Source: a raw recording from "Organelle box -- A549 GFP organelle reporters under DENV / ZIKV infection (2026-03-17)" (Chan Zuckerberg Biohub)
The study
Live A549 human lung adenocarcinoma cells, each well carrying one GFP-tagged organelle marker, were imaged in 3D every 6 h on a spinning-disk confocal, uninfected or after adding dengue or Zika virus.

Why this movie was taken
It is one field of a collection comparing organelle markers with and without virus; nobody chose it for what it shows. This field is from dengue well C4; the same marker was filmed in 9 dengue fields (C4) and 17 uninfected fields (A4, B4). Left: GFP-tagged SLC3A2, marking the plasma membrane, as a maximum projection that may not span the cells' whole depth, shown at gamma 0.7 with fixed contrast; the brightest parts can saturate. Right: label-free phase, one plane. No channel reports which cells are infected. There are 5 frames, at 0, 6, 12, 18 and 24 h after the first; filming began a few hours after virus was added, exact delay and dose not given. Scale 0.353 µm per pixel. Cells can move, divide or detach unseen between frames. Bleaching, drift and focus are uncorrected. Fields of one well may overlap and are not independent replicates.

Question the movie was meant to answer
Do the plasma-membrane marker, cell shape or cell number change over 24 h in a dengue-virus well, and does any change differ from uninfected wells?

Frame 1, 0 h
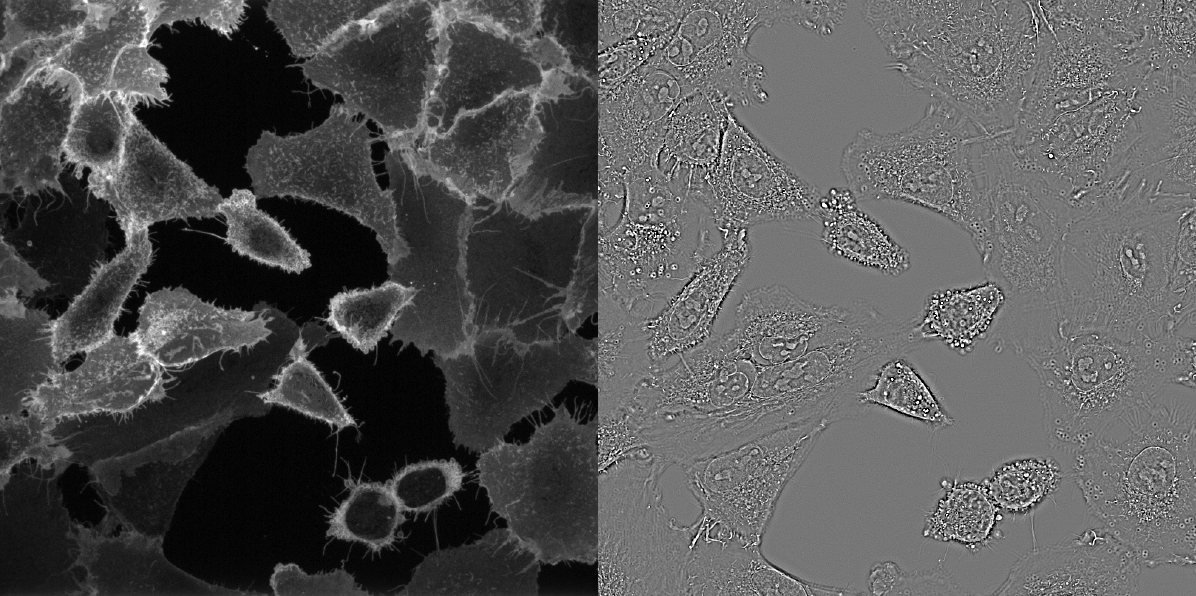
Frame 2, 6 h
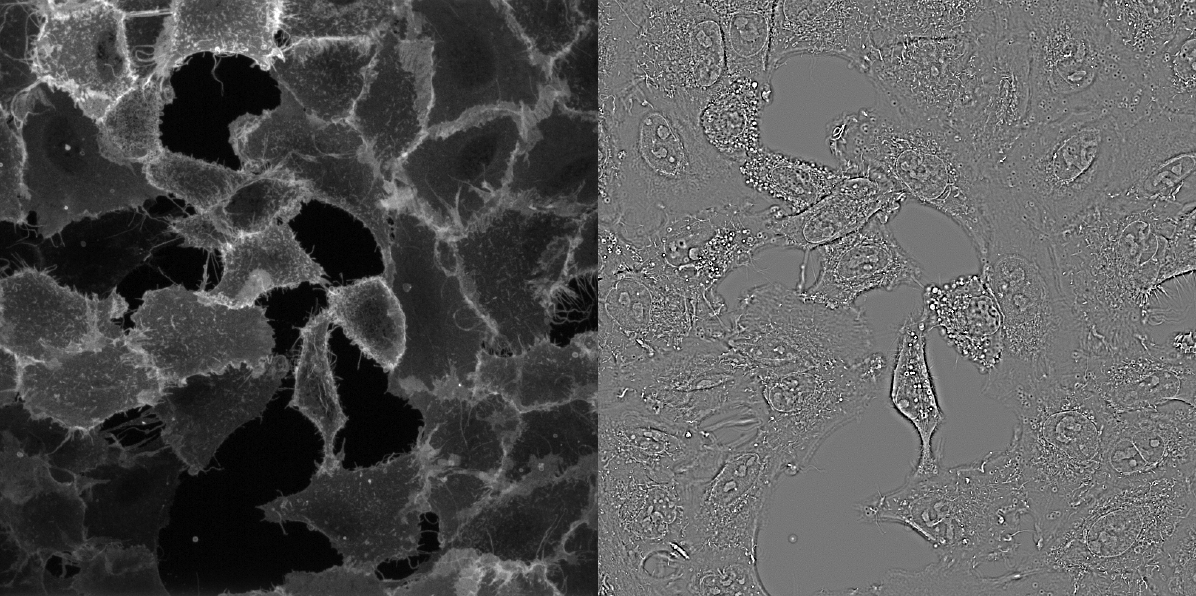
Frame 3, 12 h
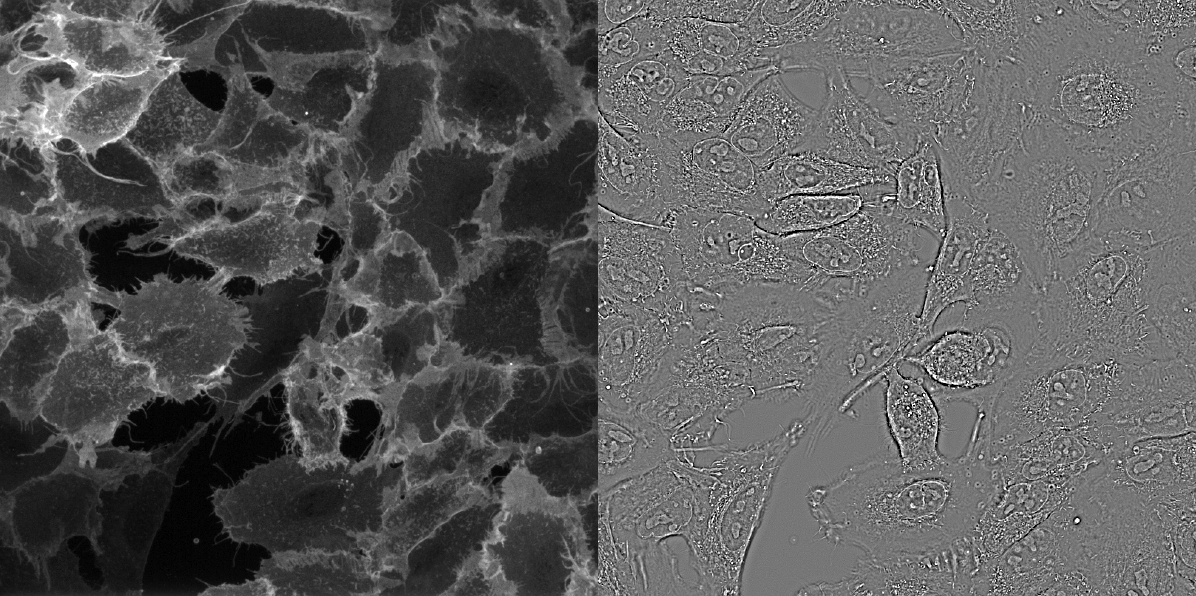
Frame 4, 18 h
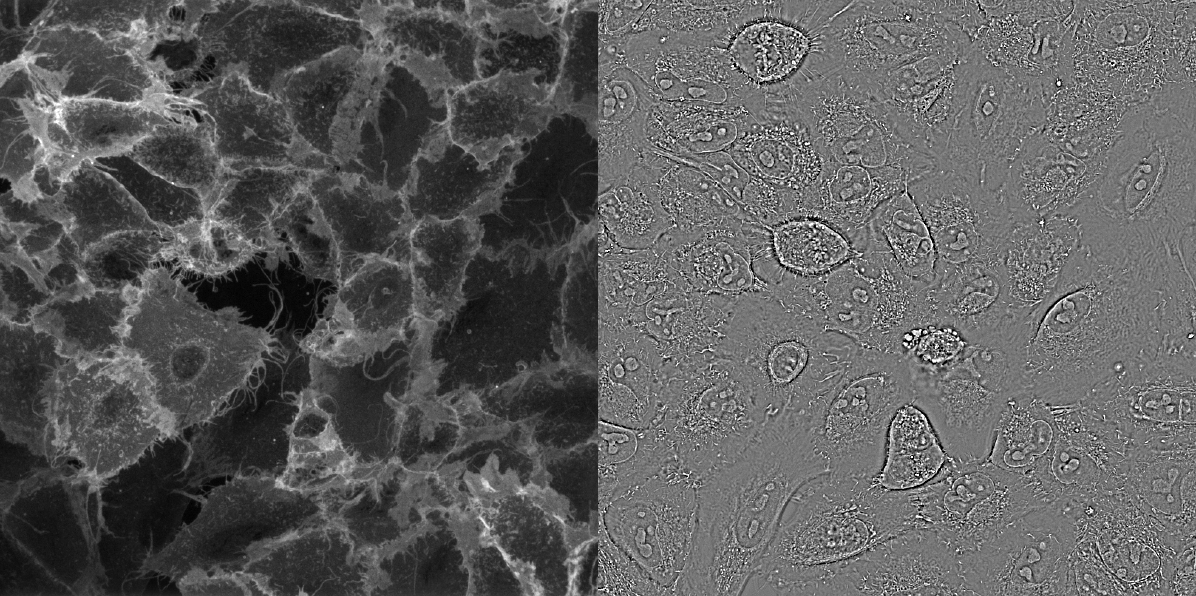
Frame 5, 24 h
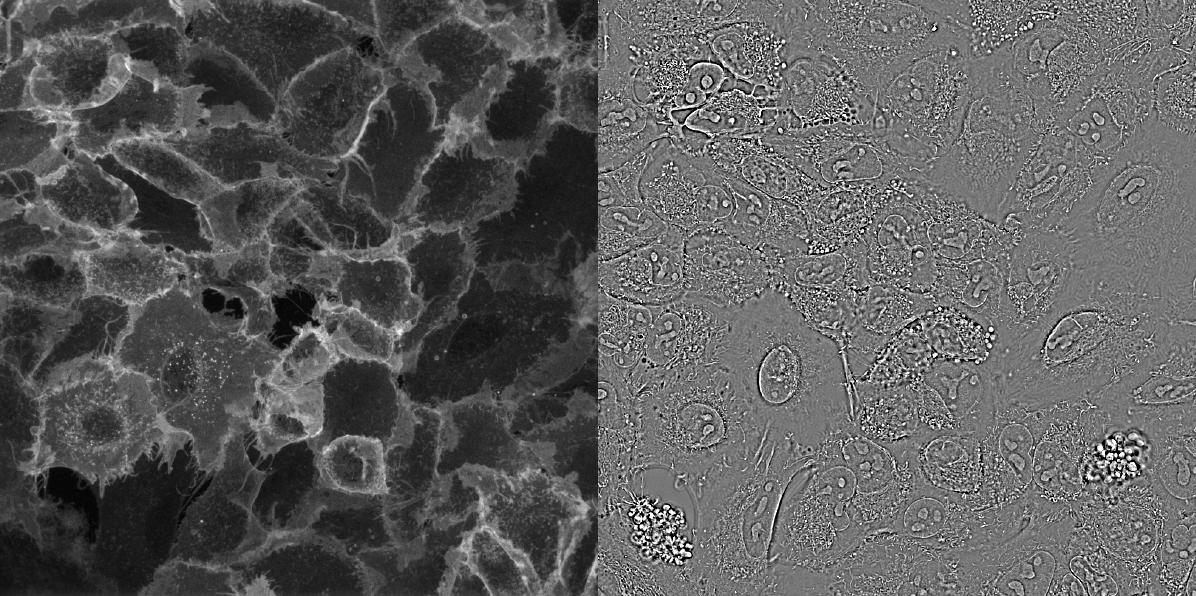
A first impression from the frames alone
Dozens of perinuclear SLC3A2 puncta appear in one flat cell between 18 and 24 h. Seen: at 18 h this cell has a mostly even SLC3A2 surface with short streaks. At 24 h many compact round puncta lie mainly on one side of its nucleus, while surface signal persists. The left neighbour is speckled at both times, and most other cells do not show this. Established: the LAT1-SLC3A2 complex can be endocytosed and sent to lysosomes in other cells. Inference: one cell may have switched to internalising or retaining the transporter chaperone, through nutrient signalling, stress or infection. A shift in focal range is a serious alternative, because the rim around this cell's nucleus also changes between the two frames.

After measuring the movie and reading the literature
Bright transporter-marker dots appear in one cell
In the flattened image of one lung-cancer cell in a dengue-virus well, about forty small bright dots of a surface-transporter protein were visible near the nucleus at 24 hours but not at 18 hours; why, and whether the dots were already there at another depth, is unknown.

What cannot be settled comes first. Without z-slices, compartment markers or an infection marker, neither the depth, the identity nor the cause of these dots can be tested here. The single viral check available, repetition in other dengue fields, failed: 0 of 2.

What is seen is clear. SLC3A2 (CD98 heavy chain, 4F2hc) normally sits at the cell surface with amino-acid transporters. One flat cell has a mostly even surface at 18 h and a one-sided spray of compact dots near its nucleus at 24 h. Moderate-contrast spots rise from 2 to 40 and high-contrast spots from 0 to 21. They hold 3.6% of the cell's signal, up from 0.9%, while surface signal falls about 9%. This is a small added pool, not an emptied surface.

It is rare in what was examined: 1 of 1,191 cell-covered windows, in 1 of 6 movies. The densest circle elsewhere holds 14 moderate-contrast spots against 36 here, and the rivals inspected are microvilli, debris or large blobs. The margin shrinks on absolute brightness, where an uninfected field comes second (20 against 16 at the stricter level). The speckled neighbour has a weaker form at both times, with a threshold-dependent change.

Could the projection have made it? Possibly. Whole-field sharpness and brightness over the nucleus are the same at 18 and 24 h, and no faint precursors were found. But fine texture in the cell rises 9%, edges around it soften 20%, the nuclear rim changes, and modest blur would hide such dots. I give one chance in four that the pool was already there outside the projected depth.

The most likely reading, about 60%, is accumulation of the complex in endosomes or lysosomes. That is inference; phase shows no matching bright granules. Whether the protein was internalised, newly made or retained is unknown. A dengue cause is unsupported, and three control fields are too few to exclude so rare an event from uninfected wells. Quiescence is weakened by published absence of transporter downregulation in seven lung-cancer lines after serum removal.

The record has no paper. The nearest opened work shows LAT1-GFP, SLC3A2's partner, internalised after PKC activation; LAPTM4b brings the complex to lysosomes with some left at the surface, and cytomegalovirus increases CD98 in endosomes. What remains new is one apparently spontaneous, time-bracketed example. The z-slices at 18 and 24 h should be checked first; LAMP1, EEA1 and viral-antigen staining would follow.

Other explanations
1. The pool already existed at 18 h outside the projected depth: ~25%. For: the projection may omit slices, the nuclear rim changes, fine texture rises 9% and nearby edge sharpness falls 20%; blur of 1.5 px would hide the spots. Against: nuclear-to-cell signal and whole-field sharpness are the same; some spots lie up to 23 µm from the nucleus, where the cell is probably thin (thickness not measured). Untestable without slices.
2. Fluorescent debris, vesicles or fibre fragments taken up or lying on top: ~10%. For: dead-looking clumps and retraction fibres nearby. Against, by eye only: spots are uniform, grouped near the nucleus and inside the area held by the cell at 18 h.
3. Surface clusters or microvilli seen end-on: ~5%. Against: microvilli in the windows inspected elsewhere are longer and more widely spread.
Triggers, all untested: dengue-induced retention (under 10%; 0 of 2 other dengue fields); entry into quiescence (weakened: serum starvation caused no transporter downregulation in seven lung-cancer lines; A549 is among the lung-cancer lines in that Methods section); nutrient, PKC or stress signalling.

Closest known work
Nearest opened: PMC6856120 (passages): LAT1-GFP, partner of SLC3A2, is internalised in HeLa after PMA through Nedd4-2; it cites 4F2hc internalisation with PMA or FTY720. Same complex; differs in drug trigger, cell line and whole-population response. What is left as new is only an apparently spontaneous, single-cell, time-bracketed example in A549, with compartment and cause unknown.
PMC4455107 (passages opened): LAPTM4b recruits LAT1-4F2hc to lysosomes while some stays at the surface; fixed HeLa, overexpression.
PMC12669767 (passages opened): TXNIP-driven SLC7A5-SLC3A2 endocytosis on entering quiescence; no transporter downregulation in seven lung-cancer lines.
PMC6058287 (passages opened): cytomegalovirus increases CD98 in EEA1 endosomes; different virus, fibroblasts.
PMC6195511 (passages opened): SLC3A2 in hepatitis C virus entry; the passages read show no puncta result.
PMC10605051 (not opened, abstract): PMA moves LAT1 to lysosomes.
PMC4594993 (not opened, abstract): basigin and CD98 redistribution.

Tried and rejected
A loose spot threshold was rejected as the main test because microvilli dominated (54 against 46). Higher contrast and roundness separated the event; a fixed-grid and absolute-brightness check kept it first, by a smaller margin on brightness. Phase gave no bright counterpart. Precursor search at 18 h found nothing. Phase-based drift registration failed; GFP registration gave -1, -3 px. Focus was tested five ways with mixed results, so a depth change is not excluded. Outlines and ellipses were hand-drawn and not blinded; thresholds were chosen after seeing the event, so no p value is given.

